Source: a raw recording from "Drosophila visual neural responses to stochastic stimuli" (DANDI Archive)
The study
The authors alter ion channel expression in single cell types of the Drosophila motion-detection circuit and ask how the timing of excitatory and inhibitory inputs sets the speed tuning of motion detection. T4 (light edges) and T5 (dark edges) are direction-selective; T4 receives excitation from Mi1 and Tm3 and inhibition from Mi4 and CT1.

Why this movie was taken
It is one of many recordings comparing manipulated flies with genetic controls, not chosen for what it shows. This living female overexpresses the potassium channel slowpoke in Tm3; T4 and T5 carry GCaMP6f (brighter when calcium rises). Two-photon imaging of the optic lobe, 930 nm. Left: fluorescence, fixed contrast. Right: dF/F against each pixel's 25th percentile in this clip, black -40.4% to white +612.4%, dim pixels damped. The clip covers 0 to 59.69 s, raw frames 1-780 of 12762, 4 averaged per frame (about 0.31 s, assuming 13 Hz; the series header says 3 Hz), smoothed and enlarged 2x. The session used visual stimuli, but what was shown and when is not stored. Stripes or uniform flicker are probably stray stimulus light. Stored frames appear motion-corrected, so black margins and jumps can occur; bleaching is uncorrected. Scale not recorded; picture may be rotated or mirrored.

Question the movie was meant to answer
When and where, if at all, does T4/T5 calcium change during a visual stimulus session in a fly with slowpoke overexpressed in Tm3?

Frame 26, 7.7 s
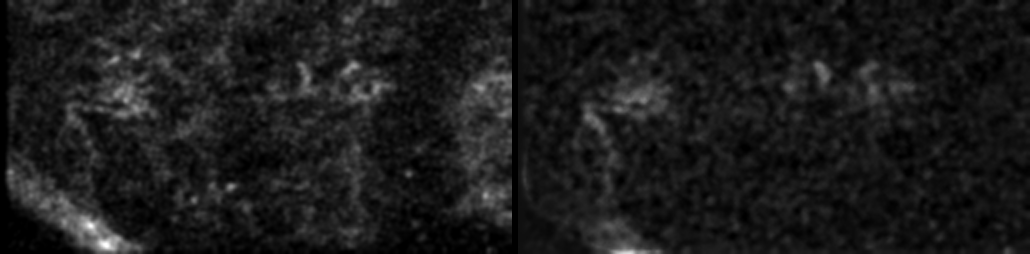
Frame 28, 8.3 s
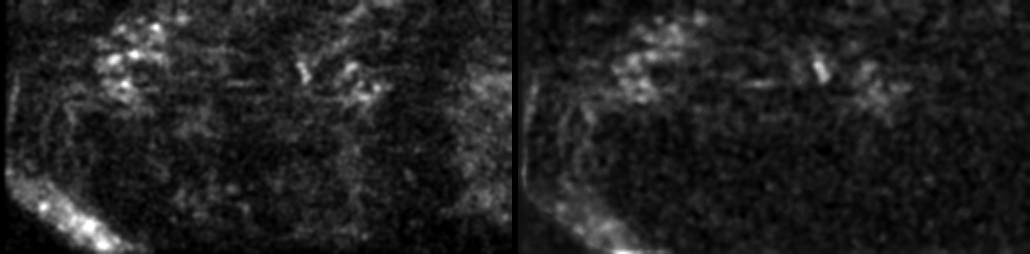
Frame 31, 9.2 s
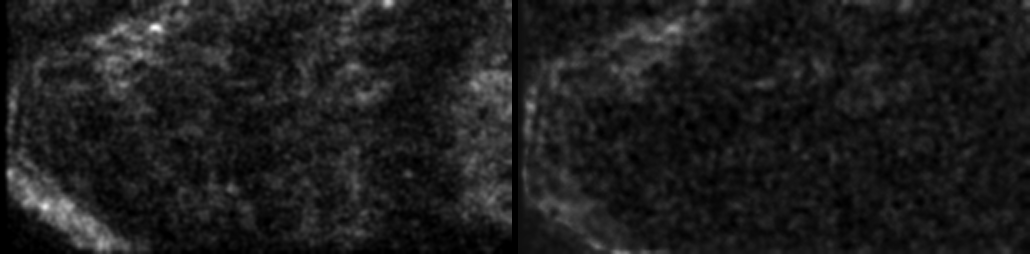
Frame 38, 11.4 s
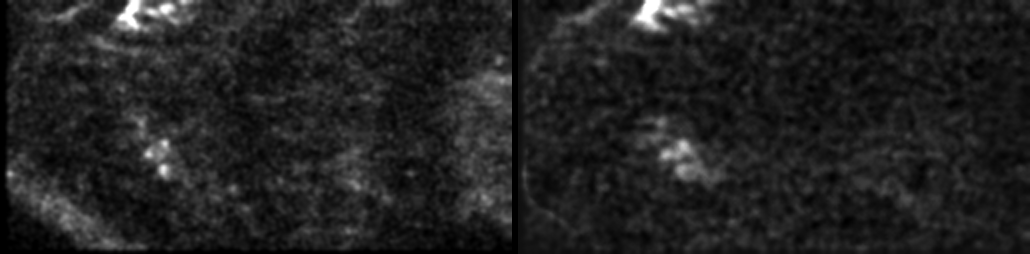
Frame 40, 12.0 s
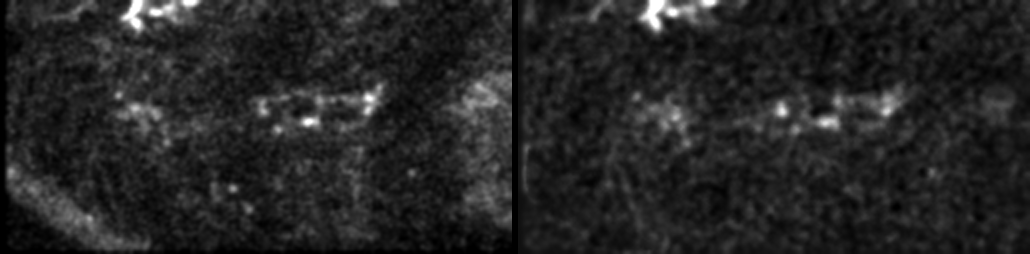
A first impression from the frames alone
A second activity front starts behind the first one within a single brightening. Frames: in cycles 1 and 3, calcium passes from the near tuft to the farther boutons and into the edge arbor (7.7-11 s; 56.0-58.8 s). The beaded strand lies on the side that sweep came from, at about the same depth. It switches on only at 11.1 and 59.1 s, three or more seconds after tuft onset, and its activity then also shifts toward the edge arbor. Inference: one edge crossing one continuous map should light the strand before the tuft, not after. The strand may belong to another lobula plate layer or direction, the plane may cut the map obliquely, or the stimulus may contain a second edge. The notes describe each group's order but not this apparent reversal.

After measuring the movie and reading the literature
Late strand front is the ordinary stimulus sweep
The late wave in the beaded strand belongs to an ordinary sweep across the motion-detector map that reverses in alternate brightenings here and in two of five other flies (a third by a looser test), whereas the earlier wave in the tuft kept its order in all three brightenings and is a separate response of unknown cause.

Two things could not be tested: what the fly saw, since no stimulus log is stored, and which layer each structure belongs to. What follows is order and timing.

T4 and T5 terminals form a map of visual space, so a moving edge should draw a travelling line of calcium. The first reader saw two such lines in one brightening and thought the second began on the wrong side. The order is real. The tuft and edge arbor brighten from 7.7, 32.0 and 56.0 s in the same order in 3 of 3 brightenings. The strand follows at 11.1 and 59.1 s, in 2 of 3, its active centre moving 30-40 display pixels towards the tuft. Row-by-row order within the lower strand column alone was not significant. Averaging four frames blurs timing by 0.31 s and cannot make a 3 s gap; frames are not duplicated.

The strand is not the anomaly. Boutons in other columns brighten with it as one front, and that front runs backwards at 34 s, with significant order both ways in one column and one way in each of two others, while the strand is nearly silent. The front reverses in 2 of 5 other flies, one being the transgene control 2183, and in a third by a looser fit. Two do not show it. A test that forward and reversed times share one centre passed in 2183 but failed in 2218, so a single edge running back and forth is likely but inferred.

At the first darkening the strand fires first and activity continues in order into tuft territory (18 rows, rho -0.80). At that depth the map looks continuous, so one edge should indeed light strand before tuft, as the reader argued.

The tuft is therefore the odd one. It keeps delay and order while the late front reverses. A smaller early response occurs in 2 of 5 other flies, including the control, but without the order, which is seen only here. A stimulus part that does not reverse, or a second edge, acting on another subtype or visual region would explain it; neither is tested. A folded map and spread from tuft to strand fit poorly.

The source paper could not be opened. Opened work describes the map and the practice of opening T4/T5 recordings with moving edges; the passages read show no two fronts in one epoch. The late front is a new instance of ordinary retinotopic responses. What remains is one fly's early ordered response, which needs the stimulus log.

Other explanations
1. A second moving edge in every epoch, always in one direction. For: the ordered tuft, 3 of 3 brightenings. Against: in 2183 the early response has no order (ON1 rho -0.01, p=0.98; ON3 +0.78, p=0.08) and 3 of 5 movies have none. Not testable without the log; about 30%, overlapping with the main reading.
2. Oblique plane through a folded map, one edge. Against: tuft order does not reverse when the late front does, and the darkening crosses strand then tuft in order. The latency-centre argument is weak (see above). About 7%.
3. Spread or network delay from tuft to strand. Against: tuft fires with the strand nearly silent in cycle 2; strand fires at 23.4 s without a preceding tuft response. About 4%.
4. Motion, stray light, averaging or display. Against: separate structures light in order after median subtraction, repeat at about 48 s, no duplicates. Four-frame averaging limits timing to 0.31 s, far below the 3 s gap. Under 2%.
5. Effect of slowpoke in Tm3. Against: both an early response and the late front occur in control 2183. The early front's order and size are found only in this fly, so an effect on those cannot be tested. About 5%.

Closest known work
Nearest opened: PMC5047565 (passages): T4/T5 terminals form a topographic map in four direction layers of the lobula plate. Same: the map that explains the late front. Differs: gratings, pooled response areas, no order within an epoch.
PMC13211874, opened (passages): T4/T5 recordings start with ON and OFF edges moving in four directions (20 deg/s) to select terminals. Same: likely kind of stimulus. Differs: another laboratory; the passages read describe no two fronts in one brightening.
PMC8371135, opened (passages): receptive fields of T5 inputs; background only.
PMC5582866, search result only, not opened: T4/T5 subtypes tuned to four directions.
Left as new: one fly in which an early, non-reversing ordered response precedes the ordinary sweep, cause unknown.

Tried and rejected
Mirror symmetry of stray-light ramps: best centres scattered (9.9-11.0 s) and no gain over unmirrored in 2225; not used.
Pooled front fits in the main movie: ON2 rho -0.14, OFF1 -0.41, OFF2 3 rows; column-wise fits used instead.
Latency centre: passes in 2183, fails in 2218; demoted.
OFF fronts: 2218 not significant (OFF1 -0.81, p=0.08; OFF2 +0.47, p=0.38); 2183 significant both ways.
ON3 in other flies: 2218 rho +0.78, p=0.14, the wrong sign for a forward sweep in a 6-frame window that ends the clip; 2183, 4 rows; 2225 and 2834, none.
Early-pixel test: strict rule 212 px in 2183 and 0 in 2225; looser rule 901 and 100. One null placement in 2405 gave 105 px, so that movie's irregular activity can pass the rule.
Early OFF pixels (39-811 in all movies) had no matched null and are not used.

